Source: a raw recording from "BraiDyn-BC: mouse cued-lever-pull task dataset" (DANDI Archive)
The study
An open collection linking cortex-wide calcium activity to behaviour while 25 water-restricted, head-fixed mice learned, over 15 sessions, to pull a lever with the right forelimb after a tone for water. The mice were also imaged at rest and under anaesthesia with sensory stimulation.

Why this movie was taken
It is an excerpt of one resting-state recording, not chosen for its content. Male VGluT1-Cre::Ai162 mouse VG1-GC#61, 117 days old, awake and satiated after training day 7; no tones or rewards, lever free to pull. GCaMP6s in excitatory neurons is imaged through the intact skull and reports population activity, not single cells. Olfactory bulbs top, visual cortex bottom, left hemisphere left. Left panel: blue-excited fluorescence, fixed contrast. Right panel: blue minus violet dF/F against each pixel's 25th percentile in the clip, -3.6% (black) to +29.5% (white); some blood-flow signal remains on vessels. 199 frames, 0-59.4 s, each averaging 9 raw frames (about 0.3 s), so faster events are blurred. Scale not recorded. Lever pulls: 1.2, 2.1, 11.3, 14.3, 17.1, 23.8, 26.4, 34.2, 35.8, 38.1-38.3, 44.4, 45.7, 55.5, 57.9-58.1, 58.4 s; no licks detected. Load-sensor movement is highest in the 2-4, 10-12, 44-46 and 58-60 s bins.

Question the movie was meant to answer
How does activity across dorsal cortex vary over time and region in an awake mouse without cues or rewards, and does it relate to spontaneous movement or lever pulls?

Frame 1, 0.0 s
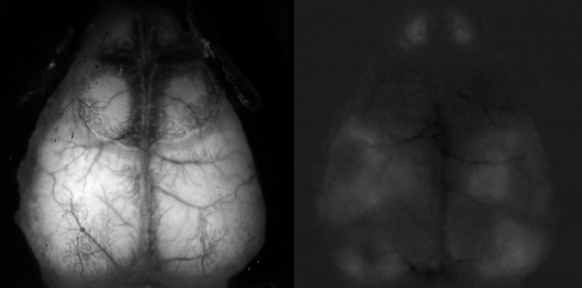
The dorsal cortex of this mouse is a sheet of interconnected sensory, motor and association areas. Its excitatory neurons exchange signals within each hemisphere, across the corpus callosum and with the thalamus, while neuromodulators released with arousal and movement set their overall excitability. When these neurons fire, calcium enters through voltage-gated channels and GCaMP6s brightens, then fades over roughly a second. Each patch therefore sums the recent spiking of many cell bodies, dendrites and axons rather than single cells. With no tone or reward and the mouse satiated, any activity must arise from internal state, self-generated movement or uncontrolled sensory input. In other awake mice, spontaneous movement engages much of dorsal cortex, and the recording asks whether that holds here.

At this moment the cortex is in a quiet state, with modest regional activity. Frontal and motor areas sit near their baseline, while calcium is mildly raised in both olfactory bulbs, in central, probably somatosensory, cortex of both hemispheres and in posterolateral visual areas. The rough left-right pairing suggests shared callosal or thalamic drive, though the patches are not perfect mirror images. The midline sinus and branching veins stay dark, probably residual blood absorption rather than neuronal silence. The first lever pull is still about a second away.

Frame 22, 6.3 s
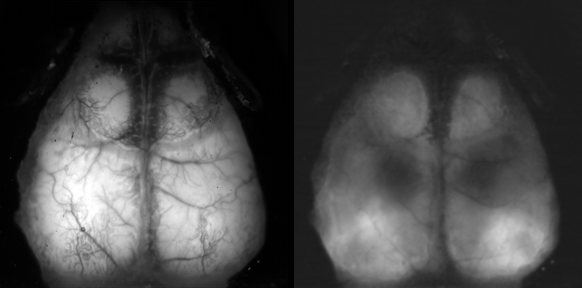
The cortex moves from a limb- and visual-type response around early movement into an abrupt, widespread bilateral activation that is not tied to a lever pull. After the pulls at 1.2 and 2.1 s, central, probably limb somatosensory, cortex rises on both sides from about 2.5% above baseline to 6% at 1.5 s and 7% at 2.4 s, as load-sensor movement increases. Posterolateral visual cortex joins it, reaching 10-11% at 2.4 s, while frontal motor cortex rises only about 2% at the first pull. The two central foci are nearly equal, so feedback from wider body or postural movement fits better than right-forelimb feedback alone. The sinus brightens sharply at 1.2 s, probably through blood or tissue movement rather than neuronal activity.

By 5.7 s only a weak visual signal, stronger on the right, stands out. At 6.0 s frontal and visual cortex then jump together, peaking at 6.3 s near 9% and 18%. Central cortex stays near 4%, so the drive is selective, and the olfactory bulbs have fallen to baseline, so they are not following this rise.

The next pull is five seconds away and load-sensor movement is low. A shift in arousal, or whisking, facial or eye movements that the lever does not detect, could recruit these areas through thalamic, callosal and neuromodulatory inputs, but the movie cannot separate these.

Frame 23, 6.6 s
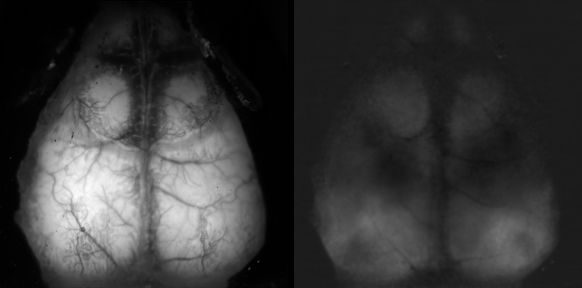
The widespread activation is collapsing almost as quickly as it appeared, with no lever pull nearby. Within one 0.3 s step, calcium falls in both hemispheres at once: frontal motor cortex drops from about 9% to 2.6% and central, probably limb somatosensory, cortex returns close to baseline. Posterior visual and neighbouring association areas lose more than half their signal but remain the most active, with the same paired pattern. The event is therefore fading in place rather than travelling across the cortex.

A shared excitatory drive has probably ended, perhaps with local inhibition curbing further spiking, while pumps and exchangers clear calcium from the neurons. Visual networks may be firing longer, or simply had more calcium to clear.

The fall is present in the blue-excited fluorescence itself, while the violet change implied by the two panels is only about 1%, so the blood-flow correction did not create it. It is still fast for GCaMP6s, whose signal in single neurons of other mice took roughly 0.4-0.65 s to halve on average, with wide spread (PMC4177405), and this movie does not explain the difference.

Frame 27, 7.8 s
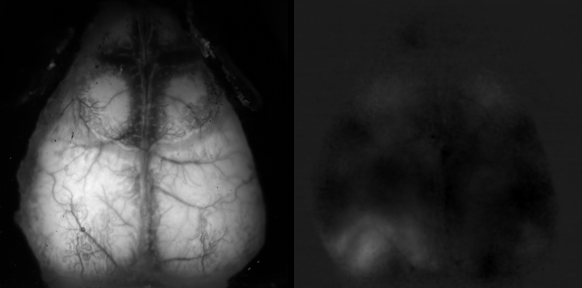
The visual cortices are now activating one hemisphere at a time, after the shared activation ended. By 6.9 s calcium has fallen to near baseline in posterior areas and below it in central and lateral, probably somatosensory, cortex. This undershoot may reflect reduced spiking after the burst, but delayed blood flow that is incompletely corrected could also produce it.

Right posterolateral visual cortex then brightens at 7.2 s and largely fades by 7.5 s. At 7.8 s the left visual region rises instead, strongest laterally with an arm toward the midline around a darker posterior patch, probably several visual areas recruited unequally. Frontal cortex rises faintly on both sides. No lever pull occurs nearby.

A global arousal signal alone would not explain this lateralised sequence. Local recurrent excitation or separate thalamic input is more likely, perhaps linked to eye movements or vision, which were not measured here. The rapid posterior fall weakens the earlier suggestion of prolonged visual firing.

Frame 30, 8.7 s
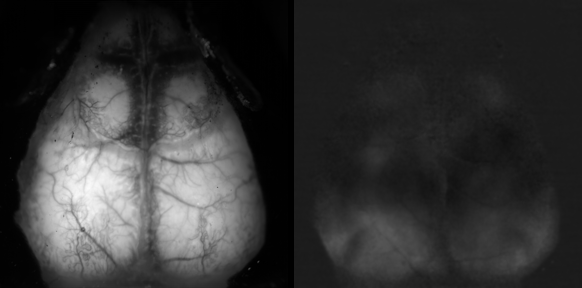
The cortex goes through a second brief, widespread activation, about 1.8 s after the first, and again without a lever pull. By 8.1 s calcium has jumped to about 10% in frontal motor cortex and to 27% in left and 16% in right visual cortex, while central, probably limb somatosensory, areas stay near 3%. It falls by a third or more at 8.4 s, and by 8.7 s only a weak bilateral posterior residue remains, with a faint focus in left central cortex.

The repeated regional pattern suggests that the same circuits are recruited by a returning shared drive, perhaps arousal or unmeasured facial or eye movement. Left visual cortex, already active at 7.8 s, is also the strongest at the peak, so the lateralised activity noted earlier may have been the leading edge of this event rather than a separate one. Recurrent and callosal excitation could have helped spread it, but the 0.3 s steps cannot show that. The rise and fall appear in blue-excited fluorescence while the implied violet signal barely changes, so they are mainly an indicator signal rather than blood flow.

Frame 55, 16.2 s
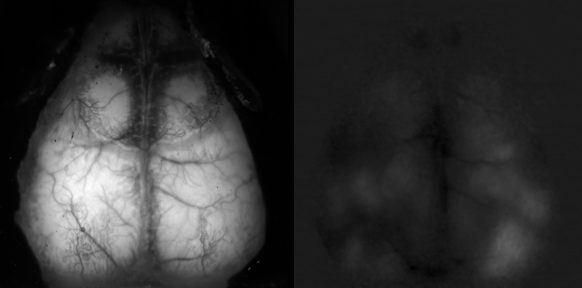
The cortex passes from a low state, broken by an isolated right visual activation, into two bilateral responses locked to lever pulls. At 9.9 s calcium lies below baseline across most of both hemispheres; as baseline is each area's lower quartile, this is a quiet level rather than proof of silencing. Right posterolateral visual cortex alone rises, peaking near 14% at 10.2 s while its left counterpart stays at its minimum. Local recurrent excitation or one-sided thalamic input fits this better than a global drive.

With the 11.3 s pull, central and lateral, probably somatosensory, cortex and visual areas rise within 0.3 s. Central cortex reaches 7-9% at 11.7 s, and both bulbs follow, strongest at 12.6-12.9 s. With the 14.3 s pull, frontal and anterolateral cortex lead at 14.4 s, and central and lateral cortex peak at 14.7 s, near 7-8%. By 16.2 s right visual cortex is the strongest remnant.

Feedback from moving limbs or whiskers probably contributes, while the bulbs could reflect sniffing. A right-forelimb command should favour the left hemisphere, yet at 12.6 s right central cortex is stronger, about 10% against 6%, so broader body movement or arousal fits better. The sinus flashes at both pulls, and the implied violet signal in central cortex falls about 4% a second later, so blood inflow shapes the later part of each response.

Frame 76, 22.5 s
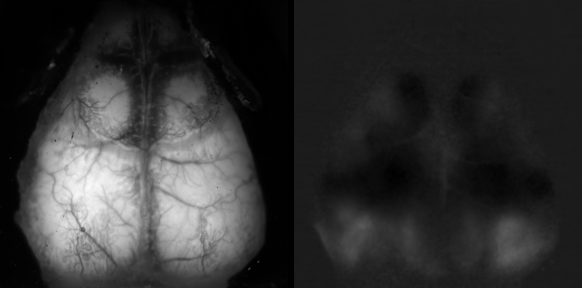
The cortex passes from a pull-associated sensorimotor activation into a series of separate frontal and visual activations, one of them strongly one-sided, while central, probably limb somatosensory, areas fall quiet. Anterolateral frontal cortex begins to rise at 16.5-16.8 s, before the 17.1 s pull. Central cortex peaks near 7.5% on both sides at 17.4 s and fades by 18.3 s, consistent with limb feedback or wider body movement. Paired visual foci peak at 18.6 s, frontal motor cortex leads at 19.2 s, and by 20.4 s its activity narrows to an anterolateral band with weak bulb signal.

At 21.3 s left visual cortex surges alone to about 20% while the right stays near 3%. The right joins only weakly at 21.6 s, and by 22.5 s both are weak, the right slightly stronger. Such a one-sided surge argues for local recurrent excitation or lateralised thalamic input, perhaps with an eye movement, rather than a global arousal signal.

The anterolateral band may reflect facial movement or sniffing; none was measured. Central cortex stays low from 20.4 s, probably through reduced thalamic drive or local inhibition, and the sinus brightening at 17.1-17.4 s accompanies the pull. This separation weakens the 8.7 s note's single shared drive: frontal and visual networks can be recruited independently.

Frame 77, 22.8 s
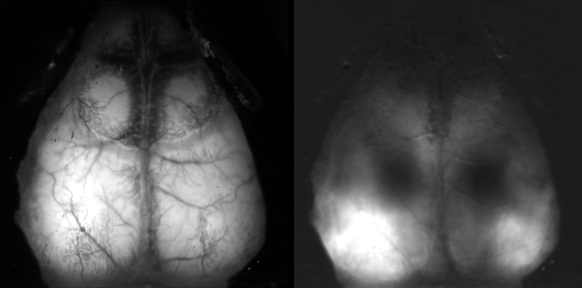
Visual cortex erupts into the strongest activation so far shown, without a lever pull. Within 0.3 s, calcium in left visual and neighbouring posterolateral cortex climbs from a weak focus to the top of the dF/F range. The blue-excited fluorescence there also brightens, so the violet correction alone does not explain the rise. The right visual focus, slightly the stronger at 22.5 s, rises less. Medial frontal and midline cortex gain modestly, while paired central, probably limb somatosensory, patches stay low and the bulbs remain near baseline.

Thalamic input or an eye movement may have started this, with recurrent excitation amplifying it on the left and callosal axons recruiting the right. The next pull is a second away, and the posterior focus argues against motor preparation. Paired bright and dark vessel edges suggest slight brain movement, but cannot explain so broad a focus. Some other GCaMP6 mouse lines show abnormal, epileptiform cortical bursts, which one frame cannot exclude here.

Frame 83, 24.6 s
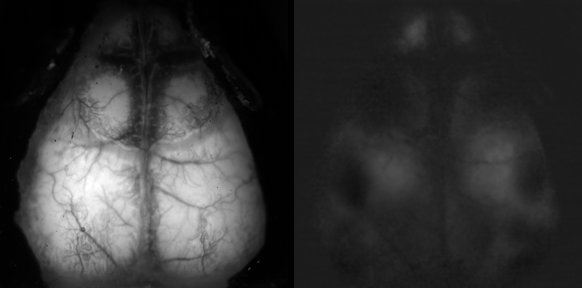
The cortex switches from a visual burst to a sensorimotor state around the 23.8 s pull. The burst fades in place on both sides, leaving weak left-dominated visual activity at 23.4 s. This stepwise decline fits calcium clearance better than the 6.6 s collapse did, and there is no visible spread into central cortex, though a brief local epileptiform discharge remains possible.

At 23.7 s frontal motor cortex rises bilaterally, but simultaneous sinus brightening suggests a blood or motion contribution. By 24.0 s central, probably limb somatosensory, cortex has joined and the bulbs begin to rise, while visual areas stay low. By 24.6 s the frontal rise has gone, leaving paired central foci and brighter bulbs.

This frontal-to-central order suggests motor output followed by limb feedback, with sniffing perhaps driving the bulbs. The right central focus is slightly stronger, so bilateral or postural movement fits better than right-forelimb feedback alone. Dark lateral patches, probably whisker cortex, may reflect inhibition or reduced whisker input.

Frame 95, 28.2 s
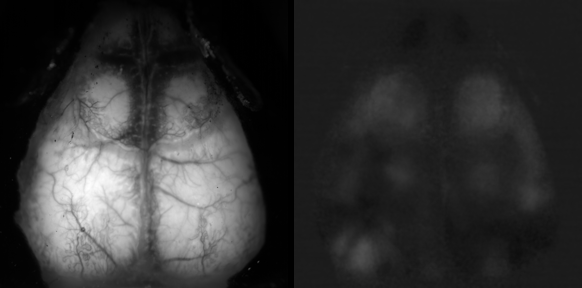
The cortex responds to the 26.4 s pull with a different sensorimotor pattern from the previous pull, and frontal cortex is recruited first. The central, probably limb somatosensory, foci fade to about 3% by 25.8 s. In the 0.3 s ending just before the recorded pull, frontal motor cortex jumps to 7% on both sides with lateral, probably face and whisker, cortex. Frontal activity peaks near 9% at 26.4 s, while medial posterior areas stay low. By 27.0 s it has gone, the bulbs have brightened and a right posterolateral focus, perhaps whisker or auditory cortex, is strongest. That focus outlasts the anterolateral dip at 27.6 s.

The frontal lead suggests motor output or preparation, although movement may begin before the lever registers it. Facial movement and sniffing accompanying the pull could explain the lateral and bulb recruitment. The sinus brightens only at 26.4 s, after the frontal rise, and the implied violet signal in frontal cortex changes by no more than about 2%, so blood flow is at most a minor part. Central cortex reaches only about 4%, so limb feedback does not follow every pull as it did in the 24.6 s note.

By 28.2 s, frontal cortex is active again bilaterally with a left visual focus, while the bulbs fall below baseline. No pull is near, so this probably reflects internal state or unmeasured movement.

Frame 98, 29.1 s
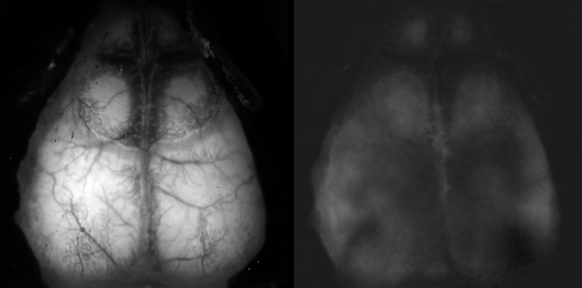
The cortex passes through another brief activation without a lever pull, the widest so far. At 28.5 s calcium jumps in both hemispheres, to about 13% in frontal motor cortex and 21% in left but only 9% in right visual cortex. Central, probably limb somatosensory, cortex joins in the same step, reaching 8%, so this event is less selective than the earlier bursts. At 28.8 s frontal cortex has lost about a third and visual cortex about half of their signal. By 29.1 s lateral and posterolateral, perhaps whisker or auditory, cortex is still moderately active at 5-9%, while part of right posterolateral visual cortex has dropped below baseline, perhaps through reduced firing or delayed blood flow.

The frontal and left visual activity at 28.2 s now looks like this burst's leading edge. As at 7.8-8.1 s, a left visual focus precedes the peak, so local recurrent excitation may combine with a shared arousal or movement-related drive. Frontal and visual networks can therefore act separately or join in one event.

The bulbs brighten only as the cortex fades, so sniffing may follow the burst rather than trigger it. The sinus stays bright, but the implied violet signal in cortex changes by only 1-2%, so most of the rise and fall comes from the calcium indicator.

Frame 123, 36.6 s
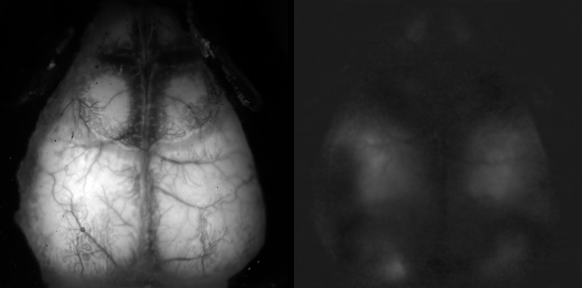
The cortex moves from a visual burst, through a low posterior state, into limb-type responses that follow the pulls at 34.2 and 35.8 s. With no pull near, posterior visual and posterolateral cortex activate together on both sides at 30.9 s, peak at 31.2 s with visual cortex at 18-20%, and fall by more than half by 31.5 s. The near-equal onset favours a shared thalamic or arousal drive. By 33.0 s lateral, probably whisker, and visual cortex lie below baseline, perhaps through reduced firing or delayed blood flow.

Central, probably limb somatosensory, cortex is faintly raised at 33.9 s, climbs with the 34.2 s pull and peaks near 8% on both sides at 34.5-34.8 s. It falls to 4% by 35.7 s, rises again to 7-8% at 36.0 s after the second pull, and is still about 5% at 36.6 s. Calcium thus follows each pull, as limb feedback should. The left side is slightly stronger over the wider central region, and its anterolateral arm, perhaps face cortex, curves around the low whisker region, but recruitment is bilateral, so postural movement probably contributes.

Frontal cortex stays at or below about 2% with no lead at 0.3 s resolution, so the 24.6 s motor-then-feedback sequence is not general. The sinus flashes at each pull and dims while the central foci persist, so they are unlikely to be blood spillover. A small left posteromedial visual focus appears separately at 36.6 s.

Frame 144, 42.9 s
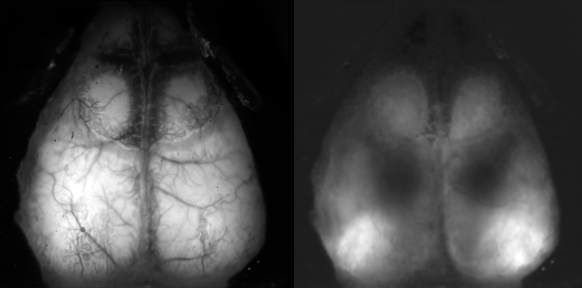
The cortex passes from pull-related sensorimotor activity through a frontal-visual burst and a low state into a strong visual burst without a pull. Limb activity has faded by 37.8 s, leaving a right visual focus. With the 38.1-38.3 s pull, frontal and anterolateral cortex rise first, to 6-11% and more on the left, and central, probably limb somatosensory, cortex follows to 7% at 38.4 s. This order fits motor output, including the face, followed by limb feedback. The bulbs brighten later, peaking at 39.0 s.

At 40.5 s, two seconds after the pull, frontal motor cortex jumps to about 13% with left visual cortex at 15% and central cortex low. This gives way to a below-baseline frontolateral and right posterior dip at 42.0 s. The sinus is bright in both lulls, so blood flow may contribute to the dip.

At 42.6 s left visual cortex ignites first, at about 15% against 6% on the right. By 42.9 s the right has overtaken it and both are near the top of the range, with moderate frontal activity, low central patches and dark bulbs. A left lead followed by right recruitment is compatible with callosal spread, though a shared thalamic drive reaching the two sides unequally would look similar. Epileptiform bursting remains possible, though unproven.

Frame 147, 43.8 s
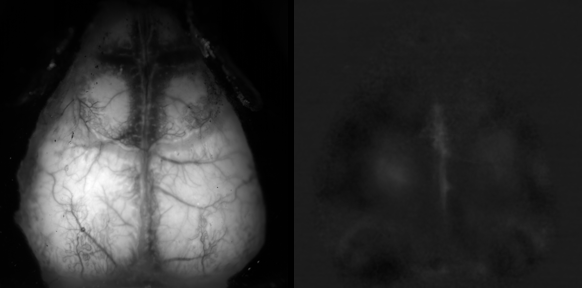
The cortex ends the visual burst in place and returns to a low state within 0.9 s. Calcium in both visual areas falls from about 25% to 15% by 43.2 s and to 5% by 43.5 s, when frontal motor activity is essentially gone. By 43.8 s parts of visual and lateral, probably whisker, cortex are below baseline. The near-synchronous fall again suggests that a shared drive has ended, with inhibition or synaptic depression probably halting recurrent firing. Blue-excited fluorescence falls with the corrected signal and the implied violet change is only about 1%, so delayed blood inflow can account for little of the fall, though it may add to the slight undershoot.

Left central, probably limb somatosensory, cortex holds near 2% while its surroundings dim, which is why it stands out. The right central region keeps falling and shows no rebound. With the next pull 0.6 s away, early limb or postural movement is possible, but a signal this faint and unchanging does not establish preparation for the pull.

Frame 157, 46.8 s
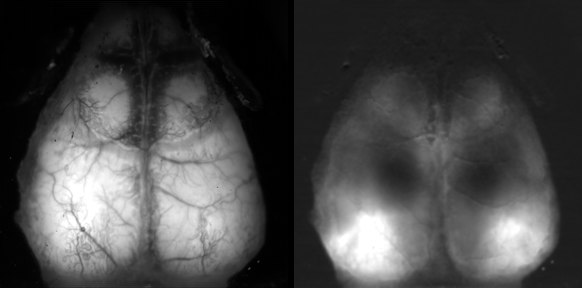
The cortex passes from a limb-type sensorimotor response into another strong visual burst. With the 44.4 s pull, the left central, probably limb somatosensory, focus begins to rise. At 44.7 s both central foci are active, left about 8% and right about 5.5%, and the bulbs have brightened, fitting right-forelimb feedback with wider movement and perhaps sniffing. This response fades by 45.3 s. The 45.7 s pull is followed by only weak, mainly frontal and lateral activity, with central cortex below 2%. Limb cortex had risen clearly with most earlier pulls, so this one may have involved less limb movement.

Right posterior visual cortex stays below baseline from 44.4 to 45.9 s, probably through reduced firing or delayed blood inflow. At 46.5 s both visual regions begin to rise, left about 9% and right 4%. By 46.8 s they have erupted, the left to the top of the range, with moderate frontal activity, low central patches and bulbs at baseline. The burst comes about a second after the pull, favouring an internal or thalamic drive, perhaps acting on recovered recurrent circuits, over limb feedback. As at 42.6 s, the left side leads. The resemblance suggests a stereotyped network event, still possibly epileptiform, while vessel edges indicate slight brain movement.

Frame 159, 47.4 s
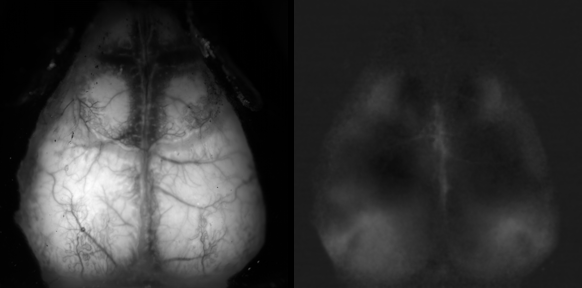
The visual burst is ending where it arose, with both hemispheres falling together. Calcium in the paired posterolateral visual areas drops steeply by 47.1 s and is only a weak residue by 47.4 s, with no spread into neighbouring cortex. This again suggests that shared drive and recurrent firing have stopped, probably through inhibition or synaptic depression. Blue-excited fluorescence also dims over left visual cortex, so the fall is not created by the violet correction alone, but it is fast for GCaMP6s and delayed blood inflow could steepen it.

Frontal cortex now separates: its medial part goes dark while a weak anterolateral band, perhaps facial motor cortex, persists on both sides. The right visual residue surrounds a darker patch, so neighbouring visual areas may be quieting unequally. The sinus stays bright as cortex fades, probably a vascular signal.

Central, probably limb somatosensory, cortex stays low, darkest on the left, so the left focus that survived the 43.8 s collapse is not a regular feature of burst endings.

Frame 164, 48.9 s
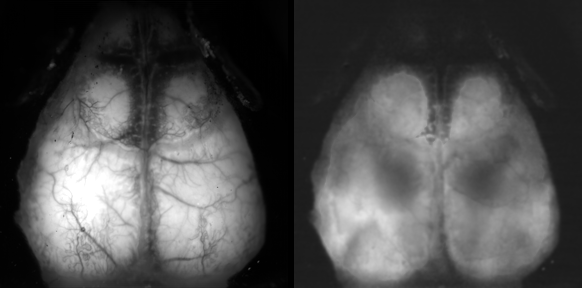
The cortex swings from a posterior low into the most widespread activation so far, with no lever pull within three seconds before it. By 48.0 s paired visual and right posterolateral cortex lie well below baseline, probably through reduced firing, with delayed blood inflow possible. The anterolateral frontal band meanwhile strengthens on both sides, reaching 9% on the left and 6.5% on the right at 48.3 s, so the weak band at 47.4 s precedes renewed activity and was not just a residue; facial movement could drive it. Small left lateral and visual foci have also appeared, the visual one ringed by low tissue.

At 48.6 s frontal cortex is active on both sides, but posterior activity is lopsided: left visual cortex is at 13% and right at 3%. By 48.9 s left posterolateral cortex reaches about 22% and the right 16%. The order, anterolateral frontal, then left posterior, then right posterior, suggests that a frontal or movement-related drive is followed by left recurrent excitation, with callosal or delayed thalamic input recruiting the right. Central, probably limb somatosensory, patches rise to 7-8% but stay relatively low, and the bulbs remain near baseline. Blue-excited fluorescence brightens on the left, supporting calcium entry, though the bright sinus shows some blood or motion signal. Epileptiform synchrony remains possible.

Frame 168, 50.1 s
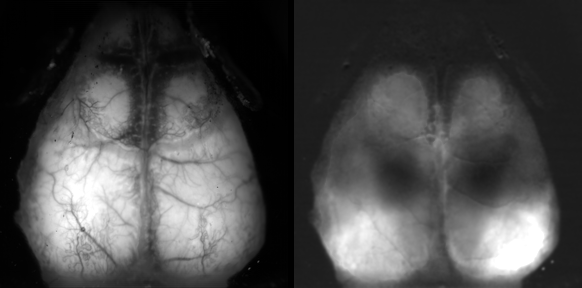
The cortex drops out of its widespread activation and, within 1.2 s, erupts into a visual burst led this time by the right hemisphere, with no lever pull near. By 49.2 s calcium has fallen by about half or more on both sides while the bulbs rise faintly. By 49.5 s frontal, central and lateral cortex are near or below baseline, with only weak paired posterolateral and visual activity.

At 49.8 s right visual cortex surges to about 19% while the left stays near 4% with a narrower lateral focus. By 50.1 s the right is at the top of the range and the left has followed to about 24%. Frontal cortex is moderately active again, but central, probably limb somatosensory, patches stay low.

Ignition amid low frontal and sensorimotor cortex suggests local visual recurrence or thalamic input, with callosal axons perhaps recruiting the left. A brain-wide artefact would not create so focal a start, and the frontal jump appears in blue-excited fluorescence with almost no implied violet change. Left leadership, seen in several earlier bursts, is therefore not fixed. The closely spaced bursts at 46.8, 48.9 and 50.1 s suggest heightened excitability, still possibly epileptiform.

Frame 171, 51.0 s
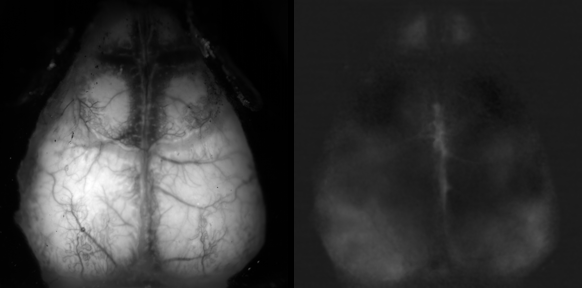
The right-led visual burst holds briefly, then ends in place in both hemispheres with no lever pull near. At 50.4 s right visual cortex has eased only slightly, while left visual and frontal motor activity persist, so the hemispheres become more alike. Calcium then falls steeply everywhere by 50.7 s, leaving a weak, paired posterolateral residue at 51.0 s. The short plateau suggests that recurrent or callosal excitation sustained firing before inhibition or synaptic depression stopped it. A decline over about 0.9 s is easier to reconcile with calcium clearance than the fastest earlier collapses.

Anterolateral frontal cortex now dips below baseline, whereas it stayed active after the 47.4 s burst, so facial motor activity is not a fixed sequel. Visual areas do not undershoot this time. The bulbs brighten as the cortex fades, as at 29.1 and 49.2 s, perhaps through a return of sniffing, though breathing was not measured. The still-bright sinus points to a vascular signal, which may deepen the frontal dip.

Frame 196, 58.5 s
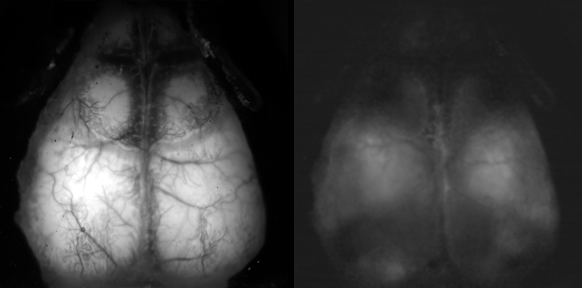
The cortex alternates between frontal and visual activations without pulls and limb-type responses after pulls, ending in the strongest central response of the movie so far. After 51.0 s anterolateral frontal cortex sinks further, and visual cortex on both sides slides to its lowest level at 52.8-53.1 s, so the undershoot missing from the 51.0 s note was only delayed. Frontal and lateral cortex then activate bilaterally at 53.4 s, to about 8-11%, while visual cortex is still low. At 54.6 s visual areas burst to 10-16%, with the left leading at 54.3 s and central patches low. By 55.5 s visual cortex has dropped again.

After the 55.5 s pull, weak central, probably limb somatosensory, foci rise to about 3.5% on both sides at 55.8 s and have faded by 56.4 s. During the pulls from 57.9 s they climb from 3.5% to 10-13% by 58.5 s, slightly stronger on the right, amid high load-sensor movement and while most visual cortex stays low. Sensory feedback from whole-body movement probably drives this, with calcium summing across pulls. Blue-excited fluorescence also brightens on the left, supporting calcium entry. Central and visual networks thus often trade places, perhaps through movement-dependent thalamic drive or inhibition.

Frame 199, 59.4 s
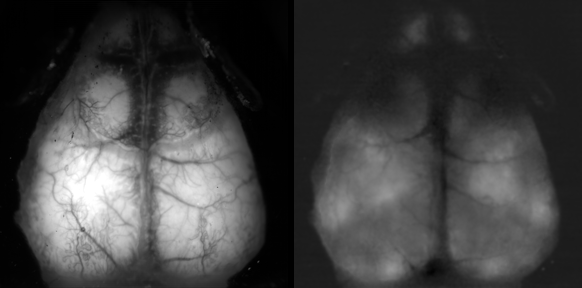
The cortex broadens its movement response from limb areas to much of posterior and lateral cortex as the movie ends, a second after the 58.4 s pull and with load-sensor movement high. The central, probably limb somatosensory, foci level off at 58.8-59.1 s, near 13% on the left and 15% on the right, then begin to ease, as expected for GCaMP6s after repeated pulls. Both bulbs brighten steadily, perhaps with sniffing. By 59.4 s, paired lateral foci, perhaps auditory or whisker cortex, and posteromedial visual foci have strengthened, while anterolateral frontal cortex stays low.

Sound, touch and visual input from the animal's own movement, plus arousal, could recruit these areas one after another through the thalamus. The visual areas rise gradually rather than erupting, and do so while limb cortex is active, so the trading of places in the 58.5 s note is only a tendency. The sinus and veins darken and the implied violet signal falls by several per cent as the diffuse rise develops, so blood flow probably contributes to it, but less plausibly to the focal pairs.

